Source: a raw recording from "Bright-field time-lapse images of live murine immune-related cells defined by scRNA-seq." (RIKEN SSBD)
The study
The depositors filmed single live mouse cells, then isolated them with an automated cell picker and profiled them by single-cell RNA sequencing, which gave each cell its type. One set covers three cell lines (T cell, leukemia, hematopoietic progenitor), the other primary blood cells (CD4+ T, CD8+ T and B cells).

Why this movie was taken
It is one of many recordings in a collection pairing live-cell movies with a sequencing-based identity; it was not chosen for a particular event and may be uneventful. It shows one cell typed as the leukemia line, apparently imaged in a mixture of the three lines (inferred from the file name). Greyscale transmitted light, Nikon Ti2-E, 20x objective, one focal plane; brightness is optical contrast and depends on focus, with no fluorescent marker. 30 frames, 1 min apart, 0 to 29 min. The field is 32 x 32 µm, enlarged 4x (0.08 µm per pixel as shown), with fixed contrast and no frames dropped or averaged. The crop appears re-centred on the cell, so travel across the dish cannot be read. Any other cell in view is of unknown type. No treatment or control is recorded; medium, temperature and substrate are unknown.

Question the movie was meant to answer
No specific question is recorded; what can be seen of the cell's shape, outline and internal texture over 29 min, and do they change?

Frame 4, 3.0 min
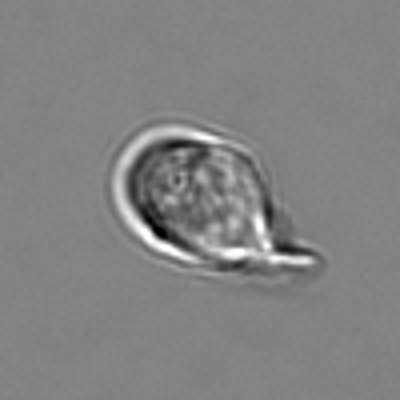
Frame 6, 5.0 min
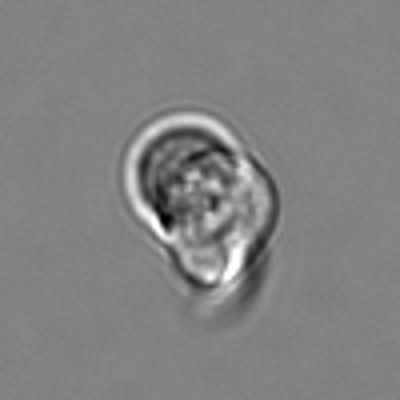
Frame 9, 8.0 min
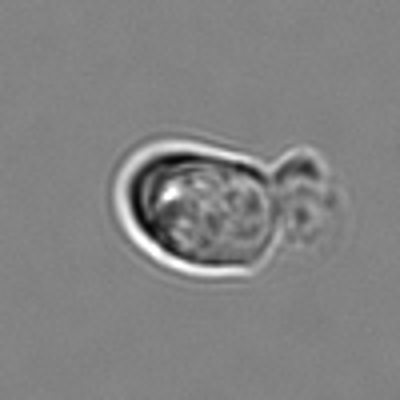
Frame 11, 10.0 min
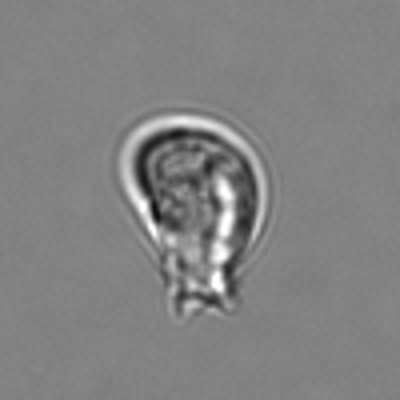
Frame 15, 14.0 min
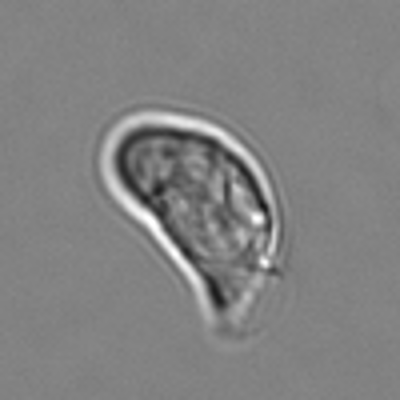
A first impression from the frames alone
The outline's optical contrast changes with motility, as if the stationary cell were held by its dome with its front off the dish. Seen: from about 3 to 13 min the strong halo mostly hugs the dome and adjacent margin, while edge contrast on the ruffling side is often weak or reversed; at 10 min it is more even. By 15-16 min, as the cell breaks away, the halo becomes nearly uniform around the thick body and mostly stays so. The cell also covered less area while stationary. The notes mention a height difference but not that its loss coincides with the onset of crawling. Inference: the cell may have stood on its rear with its front waving free, and travel began when the front landed. That would explain vigorous ruffling without movement. Thickness differences or a focus shift could also change the halo.

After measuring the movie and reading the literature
One pinned leukemia cell loses half its rim
In one mouse leukemia cell, a nine-minute stretch of staying in place coincided with the loss of the bright rim on its ruffling side, but the images cannot tell a front raised off the dish from a cell that simply rounded up, and three other tracked cells showed no such link.

What cannot be tested comes first: there is no z-stack or contact image, so whether this cell's front left the dish is not known.

What is seen is a real pause. The crop follows the cell, but a faint fixed background lets the frames be aligned. The cell covers 6-7 um per minute in two early steps, stays within about a micrometre from 3 to 14 min while its front ruffles, then leaves in two steps of about 9 um. During the first nine of those minutes the broad bright rim covers 57% of the outline against 80-87% in moving periods and a later near-stop. The loss is one-sided: the dome keeps its rim and the opposite side falls from 48 to 11 grey levels, a fifth of the outline reversing. A second measure agrees. A uniform focus shift would have changed the dome too.

The rim partly returns in two frames, 13 and 14 min, before the cell leaves. A third frame, at 12 min, looked restored but is a folded ruffle.

Two readings remain. A stopped cell may round up and thicken, altering the rim without any loss of contact. Or its rear may have been held while the front stood off the dish. I now lean to the first (about 48% against 38%). Rim coverage follows cell area in this cell, and allowing for area cuts its link with speed from 0.63 to 0.36. Against this, area and rim go the other way in two of the five other cells, and at similar area the pinned cell shows both a poorer and a fuller rim (0.60-0.62 and 0.74-0.77).

The idea that landing of the front starts travel fared worse. Of six starts after a pause in four tracked cells, one clearly and one doubtfully followed a rise in rim coverage. In this movie the rim does not lead speed: the correlation is highest at the step itself. The later near-stop keeps an even rim. Of three other tracked cells none shows a clear link: one crawls with a dome-biased rim, one barely moves with an even rim, and one has a poor rim at all speeds.

The record reports no result and no source paper was found. Tail-attached waving is described in Dictyostelium (PMC3212573), rear-attached, front-detached T cells in PMC8058417, and pivoting round an adhesion in PMC8880896. What is left is a single stop and start of unknown cause. Interference reflection or TIRF with z-stacks through several starts would settle it.

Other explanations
1. REAR-HELD, FRONT OFF THE DISH (the first reader's), about 38%. For: fixed rear, stable dome halo with one-sided reversal, partial halo return about 2 min before breakaway, known examples in other cells. Against: no contact image; the clear early return is 1 of 6 starts; the lag test shows no lead (main: halo against the following step 0.54, following frame 0.51, one to three frames earlier 0.37-0.41); the 17-19 min near-stop keeps 0.73-0.88; plate13_72 crawls with a dome-biased halo. The two readings may both be true. 
2. THIN RUFFLES AND FOLDS breaking up the halo, about 10%. For: weak side is the ruffling side; a fold did inflate frame 13. Against: ruffles at 18-19 min coexist with 0.77-0.88; broad front margins also lose or reverse it. 
3. GLOBAL FOCUS SHIFT OR DISPLAY, about 4%: dome halo and background steady; a small focus change acting on uneven height is not excluded. 
4. SEGMENTATION: very unlikely; thresholds 25, 45, relative and the template measure give the same ordering of the pinned and moving groups.

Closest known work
NEAREST: PMC3212573 (passages read): Dictyostelium occasionally attached only by the tail with the rest free in suspension, sometimes 'waving', 5-10% of wild-type cells, inferred from a fixed in-focus tail and a moving body. Same proposed state and similar evidence; differs in organism. 
PMC8058417 (passages read): human effector T cells, bistable state (citing Hornung 2020, not opened) with front detached and rear attached, VLA-4 adhesion biased to the rear. Differs in coated substrates and flow, and cells travel. 
PMC8880896 (passages read): model, citing B cells on fibronectin, of lymphocytes pivoting round a sustained adhesive area while protruding. No halo or front height. 
LEFT AS NEW: only a recorded stop and start in one mouse leukemia cell with the halo change, cause unknown.

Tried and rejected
First draft said the halo returned 3 min before travel and that small area at its return spoke against the shape reading. Both are withdrawn or weakened: frame 13 is a fold, and frames 14-15 are already larger (170-178 um2). My lean from 'front off the dish' to 'shape change' follows from that. First segmentation and edge-step metric missed the visible dome halo; replaced. Pairwise registration fails at several large steps; replaced by mosaic. The fixed dome sector gives unusable dome values in frames 18 and 23. Speeds from plate8_29 and plate11_63 discarded. Not settled: whether the background pattern belongs to dish or optics; if optics, stage error adds to tracks. RAW DATA: no projection or averaging; contrast is fixed; re-centring hides travel but cannot make a one-sided halo; 4x enlargement smooths but acts equally on both sides; a single focal plane is the true limit, since height, slope and contact are not separable; 1-min sampling limits any lead to 1-2 frames.

